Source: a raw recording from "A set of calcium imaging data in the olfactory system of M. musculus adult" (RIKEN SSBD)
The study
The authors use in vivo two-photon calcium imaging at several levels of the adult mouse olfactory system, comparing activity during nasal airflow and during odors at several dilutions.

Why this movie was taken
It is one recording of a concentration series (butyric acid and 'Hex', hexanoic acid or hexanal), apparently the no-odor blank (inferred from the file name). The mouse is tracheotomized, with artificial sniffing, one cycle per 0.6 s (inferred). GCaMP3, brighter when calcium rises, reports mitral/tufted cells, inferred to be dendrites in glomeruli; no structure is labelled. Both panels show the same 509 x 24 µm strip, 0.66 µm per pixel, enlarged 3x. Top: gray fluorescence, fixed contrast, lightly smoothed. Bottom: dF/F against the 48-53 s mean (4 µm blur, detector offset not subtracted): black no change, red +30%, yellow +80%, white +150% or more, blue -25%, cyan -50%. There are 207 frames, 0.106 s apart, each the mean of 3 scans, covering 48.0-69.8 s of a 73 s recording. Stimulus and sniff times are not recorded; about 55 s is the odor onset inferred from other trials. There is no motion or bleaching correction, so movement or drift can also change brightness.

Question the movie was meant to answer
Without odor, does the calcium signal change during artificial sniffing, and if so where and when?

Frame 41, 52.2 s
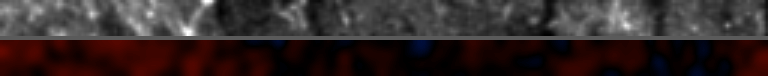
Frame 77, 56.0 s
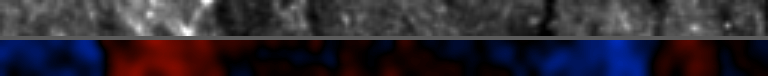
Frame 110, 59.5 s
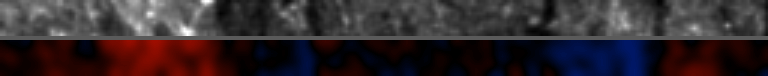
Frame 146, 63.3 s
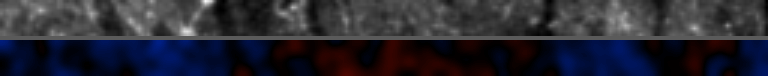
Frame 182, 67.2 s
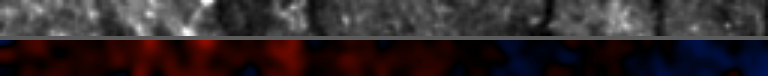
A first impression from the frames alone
One glomerulus mounts a stimulus-like response of about 6.5 s in a presumed no-odor trial. Seen: the kymograph steps from small balanced cycles to strongly raised cycles near 55.6 s. About twelve raised cycles then fade to baseline by about 62.4-62.9 s, while the outermost tuft next door barely changes at first. Earlier notes place the start about one sniff after four odor trials of this strip, with an end in nearly the same window. Established: a glomerulus can be selectively sensitive to one trace odor, and sensory neurons can also respond to airflow. Inference: residual odor or a flow change at valve switching is more likely than a spontaneous event. A very sensitive receptor input reporting contamination would explain the one-glomerulus selectivity and the late start. The trial is then not a clean zero for the concentration series.

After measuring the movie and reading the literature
A 'no-odor' trial contains a hidden stimulus response
In the one available mouse recording labelled as having no odor, some smell-processing units lit up and another went quiet for about six seconds, at nearly the same time that odors act in four other trials, so this 'blank' probably contained a weak stimulus of unknown kind.

This rests on one blank trial, with no second blank and no valve, flow or odor record, so the cause is untested.

In this mouse each sniff moves calcium in most compartments even without odor. In the trial labelled blank something more happens. A bright branching tuft, B, which had been cycling evenly, rises at 55.6 s to about 35% above baseline and fades over eleven or twelve sniffs to baseline near 62.5-62.8 s. The outermost tuft A, beyond a sharp border, does not step. Drift, saturation, duplicate frames and averaging do not explain it, and fine structure is preserved. The first reader's core observation holds.

"One glomerulus" does not. Of eight compartments, three change firmly: B and, weakly, D rise, and F falls by 21-25%, recovers at 61.2 s and overshoots by 13%. C rises too, but weakly by the step test and perhaps through light from B. The sniff rhythm grows in B, shrinks in F and is unchanged in A.

The times resemble those of real odor presentations. In four of four odor movies, onset steps centre mostly on 55.1-55.5 s and main offset steps mostly on 61.4-62.0 s; in the blank D steps at 55.20, B and F at 55.62, and F recovers at 61.23 s. None of the five movies has a comparable earlier step in B. I infer, at about 85%, that the event is locked to the stimulus window. Against it: B and F start about a sniff late, B fades without a sharp offset, F recovers slightly early, and only 22 of 73 s are visible.

What was the stimulus? B prefers Hex over butyric acid, and the blank profile resembles Hex 1:100 (0.70). But it resembles the weaker Hex 1:8100 poorly (0.20), E and G, strongly driven at Hex 1:8100, are silent, A is not suppressed, and the butyric-acid compartment D is raised. Trace odor or solvent/vial smell is the best account; Hex is not established. A flow step remains possible, but fits less well because A and B followed the sniff rhythm equally beforehand and only B stepped.

Low-dose suppression turning to excitation at higher dose is published for mitral/tufted glomeruli (PMC11908152), and contamination between trials is a recognised hazard (PMC9352350). The biology needs nothing new. The probable source, Iwata et al. 2017, was not reachable.

Practical meaning: do not use this trial as a clean zero after 55 s; 48-55 s shows no such event. Repeated blanks with new tubing, solvent-only and valve-only trials with flow logged, and a photoionization trace would decide.

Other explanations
1) Air-flow or pressure step at valve switching, sensed mechanically: about 18%. For: timing; airflow alone drives many glomeruli (stated in PMC13116878 and PMC7378796). Against: A and B have equal sniff modulation beforehand (0.125, 0.126), yet A does not step while B's modulation grows about 45% and F's falls about 40%; sniff phase in the blank is unchanged. Glomerulus-specific mechanosensitivity with lateral inhibition could still do it. Needs a valve-only trial with flow logged; cannot be run.
2) Spontaneous or centrifugal state change: about 12%. For: one trial; B's gradual fade; F recovers slightly early. Against: D, B and F steps lie within about 0.5 s of the odor onset and offset times; 0 of 5 movies shows such a step in B in the 7 s pre-stimulus. Only 22 of 73 s are visible. Needs repeated blanks; cannot be run.
3) Mislabelled low-dose odor trial: about 4%. The label comes from a file name. B is 0.35 here against 2.35 at Hex 1:8100, so the dose would have to be far lower than any opened.
4) Motion, focus, bleaching, saturation, averaging or display artefact: about 1%. Opposite signs in different compartments, negligible lateral drift, preserved structure.

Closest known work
Nearest: PMC11908152 (opened by passages): two-photon mitral/tufted glomeruli in awake mice over a dose series. Same: some glomeruli (92 of 915) are suppressed at low dose and excited at higher dose, as F would be if the blank held trace odor. Differs: known doses, not a blank. What is left: only that this particular blank carries such a pattern, a quality-control point and not new biology.
PMC9352350 (opened by passages): one or a few glomeruli respond at pico- to nanomolar odor in artificially inhaling mice; empty and solvent controls used; eductors washed against adsorption and contamination between trials. Differs: sensory input; no blank with output suppression in the passages read.
PMC13116878 (opened by passages): basal glomerular activity from airflow, intrinsic firing and, slightly, ambient odor. Differs: steady maps, not a timed event.
PMC7378796 (opened by passages): sniff locking without odor. Explains the background rhythm, not the step.
PMC5890244 (not opened, search listing only): sister mitral/tufted cells of one glomerulus show dose-dependent excitation and inhibition.

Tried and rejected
Rejected as causes: lateral drift, saturation, consecutive duplicate frames, whole-field step; focal jump, for which structure within B and F gives no sign.
Averaging and excerpting: each frame is the mean of 3 scans (0.106 s), well below the 0.6 s sniff, so averaging cannot create a six-second step with opposite signs. The uncorrected detector offset can change percentages, not signs. The excerpt (22 of 73 s, 24 um strip) hides how often such events occur elsewhere in the trial, so it limits the timing argument.
Acquisition order from baseline brightness or image offset, to test carry-over: abandoned. The near-constant saturated fraction suggests per-movie display scaling, and x offsets (0, 11.4, 8.9, 0.6, 3.0 px) do not follow file number.
Profile correlation as proof of Hex: not accepted. Neighbouring pixels are not independent, so the circular-shift result (0 for Hex 1:100, 0.008 for Hex 1:8100, 0.44 for both Bua) overstates significance.
A check was an empty script and is not used. The sniff-amplitude table in a check was cut off and repeated in a check. Contamination/solvent searches returned nothing on blank-trial responses.

